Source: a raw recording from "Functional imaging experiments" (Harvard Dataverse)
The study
27 head-fixed adult female Drosophila on an air-supported ball, each expressing GCaMP6s and tdTomato in one mushroom body output neuron type (MBON03, MBON04 or MBON22), were imaged by two-photon in five 5-min trials. Housing groups (single, group, single with no second fly introduced) are inferred from file labels.

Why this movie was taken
One recording of many, not chosen for its content. It is epoch 4 of 5, alone, 1 h after epoch 3, from a single-housed fly never given a second fly (inferred from "iso-alone"). This fly's epoch 1 is its control. Neurites of MBON04 (MBON-beta'2mp-bilateral) are shown in one plane, in three panels of one field: top, GCaMP6s (green, calcium); middle, dF/F, black (0 or less) through purple and orange to pale yellow (2.5 or more), F0 being each pixel's 20th percentile; bottom, tdTomato (magenta, calcium-insensitive). 0.311 µm/pixel; orientation unknown. 300 frames, 1.00 s apart, each the mean of 8 raw frames; aligned on tdTomato and smoothed, with edges filled by reflection. No timed stimulus; walking not shown. Focal drift, deformation and bleaching are uncorrected, so changes shared with tdTomato may not be calcium. The authors excluded the first minute because laser onset appeared to affect fluorescence. Brightness is not comparable between movies.

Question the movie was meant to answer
Does MBON04 calcium change over five minutes in a solitary fly, where and when, and is any change absent from tdTomato?

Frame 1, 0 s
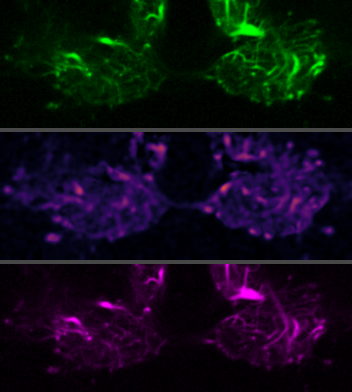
MBON04 is a mushroom body output neuron that links the two brain hemispheres. From other work, it is glutamatergic, its sparse dendrites lie in the β'2mp compartment, and it projects dense axons to both sides (PMC4273437); Kenyon cells excite those dendrites and dopamine neurons adjust the synapses. The two arbors in this plane may therefore hold more axon than dendrite. Spiking or synaptic drive admits calcium, which GCaMP6s reports with a decay of a second or more, so these one-second averages follow sustained activity and large bursts rather than single spikes. The experiment asks whether this output fluctuates in a solitary fly without a timed stimulus; tdTomato shows where the neurites are, independent of calcium.

At the start, both arbors sit above their own low baseline. dF/F is modestly raised through fine neurites on both sides and along the thin process bridging the midline, with stronger spots at varicosity-like swellings. Such shared elevation could reflect ongoing activity throughout a connected bilateral arbor, but laser onset could also produce it, and one frame cannot separate them. The thickest neurites are bright in both reporters, so their brightness probably reflects volume and expression more than calcium. The below-baseline gap beside one thick neurite suggests the tissue later shifts or changes focus, making local hot spots less secure than the broad signal.

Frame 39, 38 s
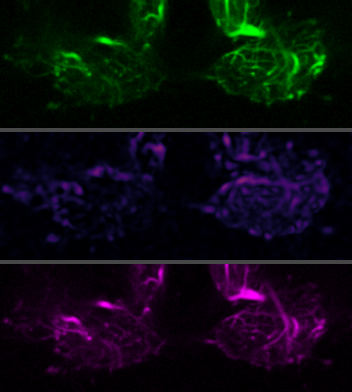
MBON04 loses calcium for longer than the first few seconds: the level in both arbors falls until about 28 s, then partly recovers by 38 s. At 6 and 23 s the tissue lies at nearly the same depth and tdTomato differs by 2% or less, yet GCaMP6s is 15-18% dimmer at 23 s, through the fine neurites of both arbors and along the oblique neurite. Waning Kenyon cell drive or spiking could do this, but the fall lies in the excluded first minute, so a laser-onset effect is as plausible. The recovery while scanning continues suggests the neuron's own activity also varies.

The sharper local changes are mechanical. The fly's brain is displaced at about 10, 14, 21 and 29 s, when thick vertical neurites and a looped midline process enter both reporters, and between these it moves through intermediate depths. The midline process and one set of swellings stand out at 0, 13 and 19 s, whereas a neurite along the upper rim of one arbor stands out at 6, 25 and 32 s. The bridge signal I noted at 0 s is therefore weak evidence for activity crossing the midline.

By 38 s the rim-bearing arbor shows mild diffuse dF/F while its partner stays lower, but this mixed plane cannot establish one-sided calcium.

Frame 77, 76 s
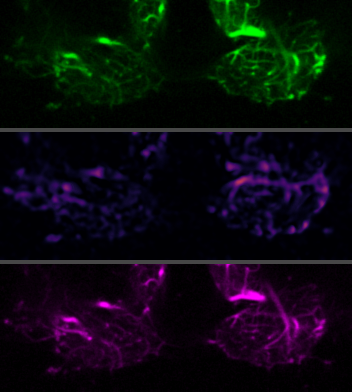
MBON04's calcium dips in both arbors from about 57 to 60 s and returns within about two seconds, by 62-63 s. The rim-bearing view recurs closely enough to show it: between 57 and 70 s GCaMP6s rises 13-17% while tdTomato changes by about 1%, and between 44 and 57 s it had fallen 6-10%. Fine neurites of both arbors carry the change. A pause and return of Kenyon cell drive or spiking would produce this, and both arbors change together, as expected for a neuron with bilateral branches.

The brain also keeps moving. Large displacements at about 49 and 73 s bring in the vertical neurites and looped midline process, and smaller depth shifts come between them. Much of the rim neurite's dF/F at 44, 57 and 70 s is therefore positional: at 57 s the rim is bright although the fine neurites are at their lowest. The strongest frame, 70 s, combines that view with raised calcium.

When similar views return at 38, 51 and 63 s, diffuse dF/F is about the same, so calcium is alike at those moments despite the dip between the last two. The one-sided elevation I noted at 38 s returns with that view, making it more likely positional than hemisphere-specific.

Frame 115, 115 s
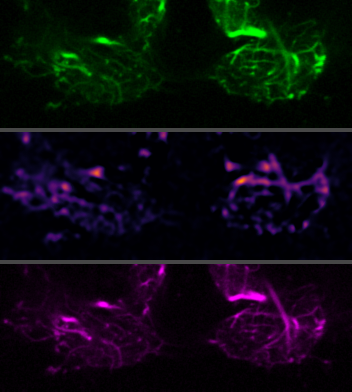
MBON04's calcium falls in both arbors after about 80 s, stays low to about 103 s, then rises within about two seconds as the fly's brain recovers from a large movement. Comparing 97 with 114 s, which show almost identical anatomy, GCaMP6s is about 25% brighter in both arbors while tdTomato differs by 3%. The gain runs through the fine neurites of both sides and is largest in the oblique neurite, at more than 50% against 6% in tdTomato, so that neurite is a real site of calcium rather than a mark of depth. A burst of spiking or shared Kenyon cell drive could fill the whole arbor this way. The rise is present by 104-105 s, persists at 109 s and is fading by 115 s.

The brain is displaced at least three times here, at about 81, 93 and 102 s. At 102-103 s thick vertical neurites and a looping midline process replace the usual view in both reporters, and their very high dF/F mostly marks neurites entering pixels that are normally dim; the familiar arbors return by 105 s. Only the last of these displacements is followed by a rise, so movement alone does not explain it. Proboscis extension or another muscle movement could displace the brain, but neither is shown.

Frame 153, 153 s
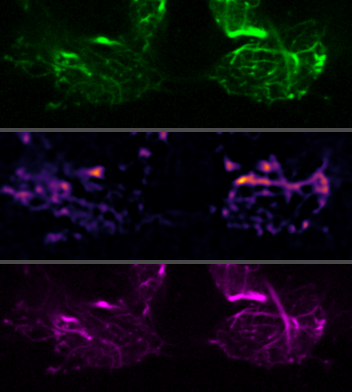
MBON04's calcium falls after about 115 s, stays low until 130 s, then rises again in both arbors by 133 s and peaks near 136 s. In closely similar views, GCaMP6s drops through the fine neurites of both arbors from 114 to 125 s by about 20% with tdTomato within 2%. At 134 s diffuse dF/F fills the spaces among the fine neurites more completely than at 115 or 153 s, and the oblique neurite gains about 15% while its tdTomato hardly changes. Residual signal in the midline process also fades by about a fifth between 121 and 128 s, consistent with the same low phase. Shared Kenyon cell drive could move both arbors together.

The fly's brain is displaced at about 120, 130, 140 and 149 s, roughly every 10 s, so the movement is recurrent rather than occasional. At 140 s the thick vertical neurites and looping process seen at 102 s return in both reporters, and their intense dF/F is again mainly displacement. The calcium rise starts just after the 130 s displacement, but the 120 s displacement comes during the low phase and is followed by no rise, so displacement does not reliably drive calcium. The rim neurite's peak at 147 s reflects both depth and moderately raised calcium, and by 153 s the arbors are nearly back to their 115 s state.

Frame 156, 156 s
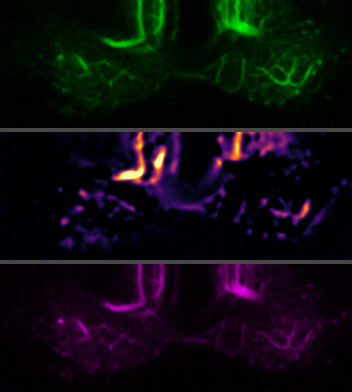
The fly's brain makes the same brief movement again, and MBON04 shows no separable calcium response. The arbors are stable from 153 to 154 s, dF/F dims throughout both at 155 s, and by 156 s the thick vertical neurites and looped midline process seen at 102 and 140 s have replaced them in both reporters. Vertical neurites are already faintly visible in tdTomato at 155 s, so that dimming probably comes from averaging the two positions within one second rather than from calcium falling, though a small fall cannot be excluded.

Loss of the rim neurite and appearance of the vertical ones within about a second also fits displacement better than GCaMP6s kinetics, since a calcium change would not redraw tdTomato. The same anatomy has now returned many times, commonly 7-10 s apart, which suggests a repeated muscle action, perhaps rhythmic proboscis extension or pumping, rather than steady drift. The curved dF/F across the midline is again tissue entering normally dim space, not evidence of activity passing between hemispheres.

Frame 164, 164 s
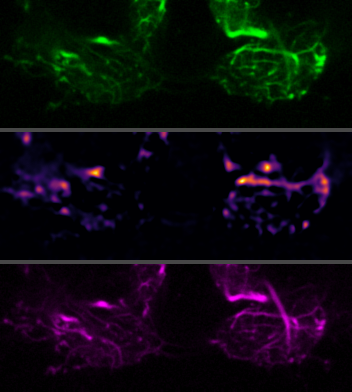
MBON04's calcium is low in both arbors once the brain has settled from this displacement. The tissue is still displaced at 157 and 158 s, and by 159 s the familiar arbors are back with only faint dF/F. By 161-163 s GCaMP6s is clearly below the level before the movement: comparing 154 with 163 s, which show the same anatomy, it is 12-18% dimmer while tdTomato is only 2-4% dimmer. The loss runs through fine neurites on both sides and along the oblique neurite, as expected if spiking or Kenyon cell drive has paused.

From 161 to 164 s dF/F climbs along the rim neurite and in the lateral swellings, which could pass for calcium building up. But the rim and oblique neurites also brighten by about 20% and 35% in tdTomato, so the plane is still creeping and most of that climb is positional. The fine neurites gain about 15% against 7% in tdTomato, leaving room for a small recovery from the low. The midline process stays nearly silent in this view, which does not exclude activity there.

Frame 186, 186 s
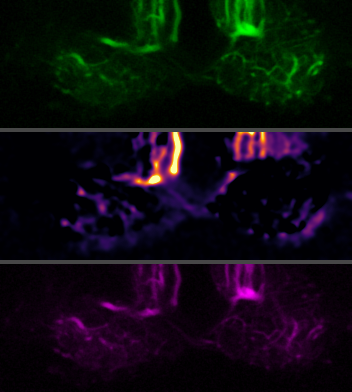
MBON04's calcium recovers from its low around 161-164 s to a raised level at about 170-176 s, in both arbors, then eases. At 173 s the view resembles that at 164 s, and GCaMP6s is about 15% brighter although tdTomato is slightly dimmer. From 171 to 179 s it falls about 10% against 1-4% in tdTomato. Diffuse dF/F at 171 s spreads through the fine neurites, more strongly in the rim-bearing arbor, as shared Kenyon cell drive or spiking would produce.

The fly's brain is displaced at about 169 s, with the looped midline process and vertical neurites in view, less far at 175 s, and again at 186 s. The calcium recovery is clear just after the 169 s displacement. At 164 and 182 s the rim and oblique neurites come into focus, so the 164 s pattern returning at 182 s is mainly depth.

At 186 s thick vertical neurites and diagonal midline processes appear in both reporters, so their intense dF/F mostly marks tissue entering dim pixels. The displacements recur every several seconds, which fits a loosely rhythmic muscle action.

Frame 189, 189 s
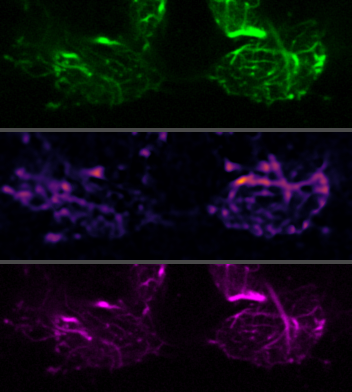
MBON04 probably carries modestly raised calcium as the fly's brain recovers from the 186 s displacement. The tissue is at an intermediate depth at 187 s, with the vertical neurites fading and a faint midline process in view, and the familiar arbors return by 188 s with weak dF/F. Across the displacement, between the closely similar views at 182 and 189 s, GCaMP6s rises 12-15% in both arbors while tdTomato rises 2-4%, which fits more spiking or shared Kenyon cell drive.

The sharper climb between 188 and 189 s is partly positional. The rim and oblique neurites gain about 23% in GCaMP6s but also 14-21% in tdTomato, and the thick bar above the rim gains dF/F mainly at its ends, as a small shift would produce. The fine neurites gain about 13% against about 5%, so only a small part is left for calcium within that second. The rim climbed in much the same way from 161 to 164 s as the tissue settled, so the return path after a displacement seems to repeat. The midline process stays almost silent in this view.

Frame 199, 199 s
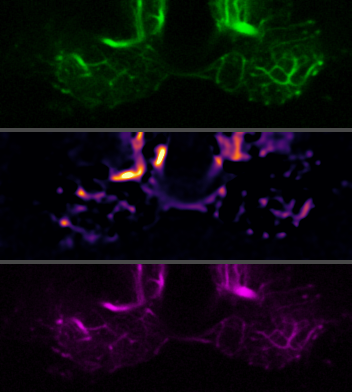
MBON04's calcium probably stays modestly raised until about 191 s and is lower by 196 s, before the fly's brain makes another large displacement. The fall at 192 to 194 s cannot be read as calcium alone, because the vertical neurites and a faint midline process shift into view. At 196 s, however, tdTomato again closely matches 191 s, to within 2%, while GCaMP6s is 6-10% weaker in both arbors. That fits a small decline in spiking or shared Kenyon cell drive. The rim neurite and the ends of the thick bar regain much of their dF/F with this view, so I now attribute more of their 189 s signal to depth.

The midline process emerges slightly at 197 s, and by 199 s thick neurites and the looped process appear in both reporters. The dark gaps in the arbors then mark neurites leaving their usual pixels, not inhibition. The smaller shift at 193-194 s falls about midway between the large displacements at 186 and 199 s, so the swings keep a loose rhythm of several seconds, as a repeated muscle action might produce.

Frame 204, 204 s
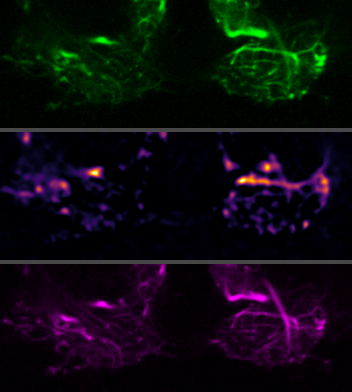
MBON04 shows no calcium rise as the fly's brain recovers from this displacement; its calcium is probably lower than before. The quick phase of recovery ends by 201 s: the looped midline process and vertical neurites fade and the familiar arbors return with faint, even dF/F, near baseline. The slow phase runs to 204 s, as the rim neurite, lateral swellings and ends of the thick bar climb steadily.

That climb could pass for GCaMP6s filling after a burst, but tdTomato changes too. The rim and oblique neurites sharpen, the bar lengthens, and faint new midline strands appear, so the plane is probably still creeping as tissue or muscles relax. The fine neurites tell the opposite story: compared with 189 s they are about 13% dimmer in both arbors at 204 s, while tdTomato there is level or slightly brighter. Less Kenyon cell drive or spiking would do this, though the views differ a little in depth.

Bright rim neurites over quiet fine ones at 204 s repeat the pattern at 164 s, in nearly identical anatomy, so that pattern is a view of the tissue rather than a movement-linked calcium response.

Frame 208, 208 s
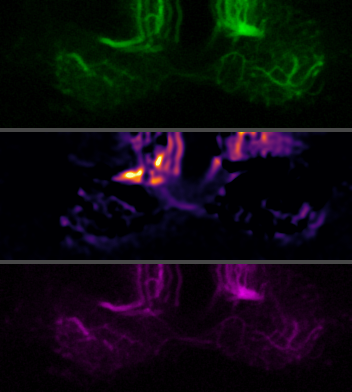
MBON04's calcium stays low while the fly's brain starts another large displacement, and no further calcium change can be separated from the movement. From 204 to 205 s dF/F fades along the rim and oblique neurites and in the partner arbor's lateral patches, but tdTomato dims by the same amount: about 6% along the rim and 16% along the oblique neurite in both reporters. That is the creeping plane reversing direction, not GCaMP6s decaying.

The wider dimming at 206 s is no more informative, because tdTomato also softens and shifts slightly as movement begins. By 207 s the rim neurite gives way to other neurites and a thin midline process in both reporters, and by 208 s the thick vertical neurites fill in. The bright dF/F and midline arc therefore mark arriving tissue. The same anatomy returning about 9 s after the previous displacement again suggests a repeated, loosely rhythmic movement.

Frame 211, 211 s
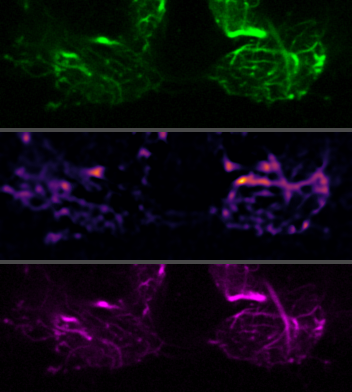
MBON04's calcium is probably higher after this displacement than before it. The tissue is still displaced at 209 s, with the L-shaped thick neurite and midline process present in both reporters. By 210 s these have largely gone and the familiar arbors are back with faint dF/F. Comparing 204 with 211 s, in similar views, GCaMP6s is 6-9% brighter across both arbors while tdTomato is slightly dimmer, and the fine neurites fill in on both sides. That fits renewed spiking or Kenyon cell drive after the low phase, of a size well below the rise around 104 s.

The sharp climb between 210 and 211 s is mostly depth. The rim neurite gains nearly 50% in GCaMP6s but also nearly 40% in tdTomato, the oblique neurite gains more in tdTomato than in GCaMP6s, the bar above the rim widens, and the vertical neurites above it fade. The same structures climbed more slowly up to 204 s, so the tissue does not always settle at the same speed.

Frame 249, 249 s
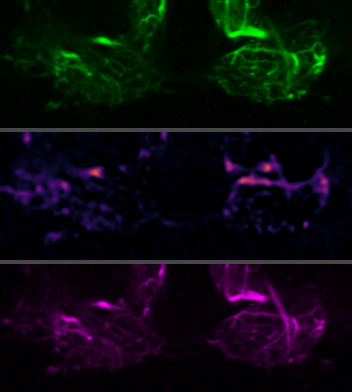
MBON04's calcium is raised in both arbors around 220-236 s, more clearly in one than the other, and is lower at 243 and 249 s. Between 205 and 220 s, in closely matched views, GCaMP6s gains 21% in one arbor and 8% in the rim-bearing one while tdTomato loses 1-3%. At 236 s dF/F almost reproduces the 211 s pattern, with calcium level or slightly higher. Sustained Kenyon cell drive or spiking would hold it there.

From 236 to 249 s, GCaMP6s falls about 10% in both arbors while their tdTomato is unchanged, and the oblique neurite loses over 20% although its tdTomato does not. The decline is not steady: the signal partly recovers at 244-247 s, dips at 248-249 s and is recovering by 250 s, so brief lapses in drive fit better than one slow decay. A faint midline strand in tdTomato by 249 s shows a small depth change, which may explain part of it.

Smaller displacements at about 223, 229 and 238 s bring the midline process and vertical neurites into view in both reporters and hide the rim neurite, so the low signal at 224 and 230 s is mainly positional.

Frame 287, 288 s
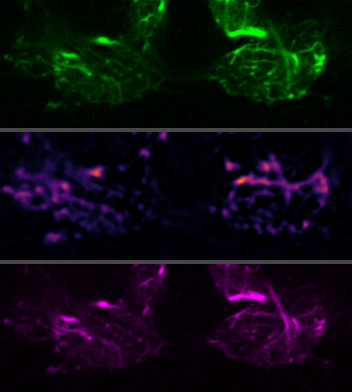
MBON04's calcium stays near or slightly above its usual level here, with no clear event, while the fly's brain keeps shifting depth. From 255 to 262 s the diffuse dF/F in both arbors weakens, but tdTomato falls by a similar 5-6%, and along the oblique neurite by more than GCaMP6s does. From 268 to 274 s both arbors dim by 4-7% in GCaMP6s and about 7% in tdTomato, and they recover together by 288 s. These changes are shared by both reporters, so they are movement of the tissue rather than changes in Kenyon cell drive or spiking.

Where views match closely, GCaMP6s at 257 s lies within about 3% of that at 283 and 288 s, so the neuron's activity is steadier over these 30 s than it was earlier. A brief, small increase near 260 s is possible. Moderate displacements at about 254, 270 and 278 s bring in the vertical neurites and midline process but less completely than at 208 s, so the recurrent movement has weakened without stopping. The quiet calcium beside continuing movement also shows that moderate displacement need not alter MBON04 activity.

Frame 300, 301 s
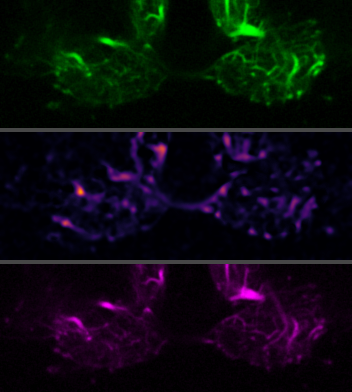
MBON04 ends the recording with a clear calcium change: a fall in both arbors by about 292 s that lasts to 299 s, then a bilateral rise by 301 s. The brain alternates between familiar depths, so similar views can be compared. In the rim-bearing view, GCaMP6s at 297 s is 10-15% below 288 s while tdTomato differs by 2%, with losses through the fine neurites and along the oblique neurite.

In the other view, the fine neurites of both arbors gain about 25% between 294 and 301 s, against 1% in tdTomato. The rise takes about two seconds and begins as the brain passes through another displacement at about 300 s. It is nearly as large as the rise around 104 s and fits a burst of spiking or shared Kenyon cell drive.

The midline process brightens too. A depth difference adds to its gain since 294 s, but between the last two frames its GCaMP6s rises about a fifth while its tdTomato falls by a similar fraction. Its rise together with both arbors is better evidence for calcium there than at 0 s, but does not show direction of travel.

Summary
MBON04 carries mushroom body output to both sides of the brain. From other work, it is glutamatergic, with sparse dendrites in β'2mp and dense bilateral axons (PMC4273437); Kenyon cells drive it and dopamine tunes those synapses. GCaMP6s reports the accompanying calcium, and tdTomato shows where the neurites are. Calcium starts high and falls to about 28 s. Afterwards it moves between higher and lower levels in both arbors together: low near 57-60, 82-103, 116-130, 160-164, 202-208 and 292-299 s, with rises near 62, 104, 131-133, 170, 209 and 300 s. Several take only about two seconds. It is steadier from about 250 to 290 s. Over this lies brain movement, swinging every several seconds, with some 20 larger displacements. These redraw tdTomato and explain the most intense dF/F and much of the rim neurite's signal.

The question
Yes, within this fly: MBON04 calcium changes over the five minutes, and the changes are absent from tdTomato. In frames with matched anatomy, GCaMP6s rises about 25% from 97 to 114 s (tdTomato 3%), falls 12-18% from 154 to 163 s (tdTomato 2-4%), falls 10-15% from 288 to 297 s (tdTomato 2%) and rises about 20% from 294 to 301 s (tdTomato 1%). The fine neurites of both arbors and the oblique neurite carry the changes; the thickest bar hardly changes. The early fall is also real, 15-18% from 6 to 23 s with tdTomato within 2%, but lies in the excluded minute. Comparing 0 with 301 s does not show it, because tdTomato is also about 20-25% brighter at 0 s. One fly without a behavioural record cannot link any of this to solitude.

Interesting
First, calcium in the two arbors fluctuates together (correlation 0.82 after allowing for depth) with no lag at one-second resolution. Shared Kenyon cell drive could do this, or simply bilateral projections, since each arbor may contain neurites from both cells. Confidence in the fluctuation is high, in its cause low. This fly's first recording, with much stiller tissue after the first 10 s, also shows bilateral changes beyond tdTomato, so movement is not needed for them. Labelling or silencing one cell would test the source.

Second, the brain moves with a loose rhythm of about 7-10 s and returns to much the same displaced anatomy, less strongly after about 210 s. Rhythmic proboscis extension, another muscle or pumping could cause it. I am confident of the movement, not of its cause. Calcium rose after some displacements (102, 130, 169, 208 s) and fell after others, with no change on average over 21, so movement is not a consistent trigger. Face and leg video with volumetric imaging would test both.

Third, the early elevation could be a response to laser light or heat, or arousal that subsides. This fly's last recording, with stiller tissue, also starts about 25% high and falls within about 10 s, which favours scan onset. Repeated shutter openings, different laser powers, blind flies and a calcium-insensitive green reporter would separate these.

